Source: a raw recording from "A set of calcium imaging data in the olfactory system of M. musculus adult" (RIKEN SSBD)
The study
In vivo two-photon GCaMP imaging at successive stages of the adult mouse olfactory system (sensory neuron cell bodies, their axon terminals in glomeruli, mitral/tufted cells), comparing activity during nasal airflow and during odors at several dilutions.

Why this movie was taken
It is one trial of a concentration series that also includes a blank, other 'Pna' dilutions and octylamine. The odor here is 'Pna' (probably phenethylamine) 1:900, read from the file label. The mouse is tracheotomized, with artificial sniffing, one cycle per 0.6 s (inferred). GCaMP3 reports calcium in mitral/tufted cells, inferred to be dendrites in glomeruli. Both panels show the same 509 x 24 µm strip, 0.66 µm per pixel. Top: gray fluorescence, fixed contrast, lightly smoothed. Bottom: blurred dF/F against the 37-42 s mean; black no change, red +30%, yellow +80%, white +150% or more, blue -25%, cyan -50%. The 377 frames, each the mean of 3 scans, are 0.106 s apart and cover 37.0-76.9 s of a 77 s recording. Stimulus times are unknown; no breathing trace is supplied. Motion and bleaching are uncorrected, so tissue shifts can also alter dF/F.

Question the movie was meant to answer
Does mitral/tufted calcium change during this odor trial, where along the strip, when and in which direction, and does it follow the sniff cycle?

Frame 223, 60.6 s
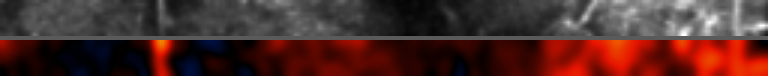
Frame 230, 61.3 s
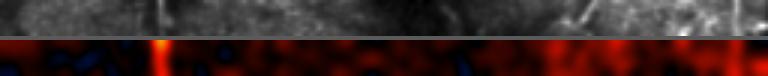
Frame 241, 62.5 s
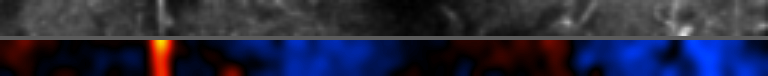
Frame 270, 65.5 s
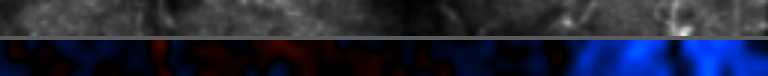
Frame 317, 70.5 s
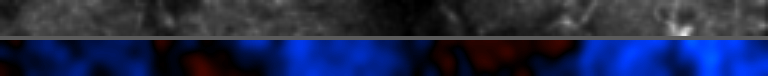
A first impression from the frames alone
The glomerulus most excited by odor then stops following airflow for at least 8 s. Seen: tuft calcium falls from odor excitation to about 14% below its mean by 62.5 s and stays 15-19% down until airflow probably stops. Its sniff swing drops to about 0.4% and later recovers only to 1-2%. The margin was also excited by odor, but its full rhythm returns by about 65 s. The blank keeps a 5-6% swing. When the rhythm stops near 70 s, the bright territory sinks only a few percent more, so its airflow-driven calcium was already nearly gone. Known: airflow alone can drive some sensory neurons, and calcium entry or adaptation can outlast an odor. Inference: odor may cross-adapt the mechanical response in the same sensory neurons, or leave long presynaptic or periglomerular inhibition. The contrast with the margin points to a glomerulus-specific aftereffect, possibly scaled to the strength of excitation.

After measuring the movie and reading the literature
A glomerulus briefly loses airflow rhythm after odor
In one mouse, after two of three trials with the same odor, one strongly excited zone of the smell centre nearly stopped responding to puffs of plain air for about three seconds and regained only a third to half of its response before the airflow ended, while a neighbouring excited zone recovered within about two seconds.

Limits first. One mouse, one strip and one trial per condition were available, with no sensory-terminal movie, drug or repeat. The cause cannot be tested here, and the proposed scaling with excitation failed across territories.

Artificial sniffing alone makes mitral/tufted calcium rise and fall at 1.67 Hz. In the brightest territory, Pna 1:900 raises mean fluorescence from 70 to 128 units and triples the swing. When odor ends near 61-62 s, calcium undershoots and the swing falls to 8% of its pre-odor size at 62.3-65 s, then recovers to 32% and 49%. 'Stops for at least 8 s' overstates this: near silence lasts about three seconds, followed by incomplete recovery before the rhythm stops at 70 s. The level does sit near its later no-airflow value. The margin, also excited, dips for under two seconds, returns by about 64 s and overshoots, so airflow is still delivered.

Processing did not produce it. Scan averaging keeps 95% of such a swing, and a pre-odor-sized swing injected into the trough was recovered. Registration shift is at most 0.2 displayed pixel, and a filament crossing the territory keeps its brightness.

Near-loss occurs after 2 of 3 Pna trials (swing 0.09 and 0.12); at 1:100 it is halved (0.51). After the blank it is 1.05, and after octylamine 1.88. Within this territory the loss goes with sustained excitation: at 1:100 the response collapses within two seconds.

Several measurements go against a general rule. Of six strongly excited territory-trials, only two show near-loss. The margin keeps 0.94-1.82 in all four of its own. Excitation does not predict the loss over 12 Pna territory-trials. The left territory, not excited, falls to 0.17 after octylamine. The blank itself halves the bright territory's swing during its stimulus window. File number is confounded with dose.

An unlisted feature: the returning rhythm is early by 16, 35 and 42 degrees in 3 of 3 Pna trials, towards its odor-period phase, outside the range of baseline windows. The margin is 10-15 degrees late in all three, and octylamine gives 40 degrees late in the bright territory. Trace odor or an altered balance of inputs could do this.

I therefore claim only an aftereffect in one territory. Reduced sensory input is slightly favoured over lasting local inhibition, because habituation (PMC4585128) and mitral/tufted suppression (PMC8059884) have been traced largely to input. Imaging sensory terminals after odor offset would separate them.

The record does not mention this. The probable paper, Iwata et al. 2017, was not readable and may plot it. Post-odor adaptation is well known; what remains new, among papers I could open, is the plain-air rhythm vanishing and returning early within seconds.

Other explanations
1. Local inhibition outlasting odor (presynaptic GABA-B, periglomerular or granule): about 35%. For: the territory is halved during the blank's 56-61 s window and cut to about 30% during octylamine; the unexcited left territory loses rhythm after octylamine; a thin stripe near column 53 stays bright until about 64 s. Against: no drug or interneuron data.
2. Intrinsic M/T after-hyperpolarization: about 10%. Several seconds is long, and it does not explain the margin's fast recovery.
3. Lingering trace odor: possible contributor. For: the returning rhythm keeps an odor-like early phase; at 1:100 the margin stays raised. Against as sole cause: the trough is deepest at the two lower concentrations, unless a trace inhibits.
4. Valve or flow change at odor end: about 5%; the blank has a change at these times but recovers to 1.05.
5. Focus, bleaching, averaging or display: <5%; injected-swing test passed, filament and other territories preserved. The slow decline before odor (78 to 70) is too small to explain a 90% swing loss.

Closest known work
Nearest, PMC4585128 (passages read): mouse GCaMP2 glomeruli; 30 s of odor lowers later odor responses to about 70% at 1 min, recovering by about 6 min, attributed to sensory neurons. Same: odor-induced glomerular depression. Differs: tests odor pulses over minutes; left as new here is loss and phase-advanced return of the plain-air rhythm over seconds, in one territory.
PMC8059884 (passages read): glutamate and M/T calcium; M/T suppression usually mirrors glutamate suppression. Passages concern odor periods.
PMC8578712 (passages read): circuit contributions to glutamate drive; suppression scored only to 500 ms after odor in passages read.
PMC6597857 (passages read): artificial inhalation; small transients just after odor ascribed to incomplete clearance; clean-air responses rare.
PMC7378796 (passages read): sniff-locking; no post-odor loss in passages read.
PMC13116878 (passages read): basal activity depends on airflow, minutes timescale.
PMC3578271 (passages read): OFF and inhibited juxtaglomerular cells.
PMC4672005, PMC6397952 (opened): passages found did not settle this.
PMC3761593 (odor afterimage) and PMC4299258 (receptor mechanosensitivity) could not be opened; leads only.

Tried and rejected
Focal shift or drift (all thirds of the territory lose the swing). Duplicates and saturation. Averaging, rounding and black clipping. Failed sniff pacing (margin keeps rhythm). Positive control: the measure sees about 8-25 units before and during odor, 0.2 after the rhythm stops. Simple concentration scaling: rejected, 1:100 has the weakest loss. Scaling with excitation across territories: rejected (rho -0.13, p 0.70). Complete 8-s stop: rejected.
Other results against exclusivity: middle-left and left territories, little excited, also run at 0.58-0.87 after Pna; left falls to 0.17 after octylamine.

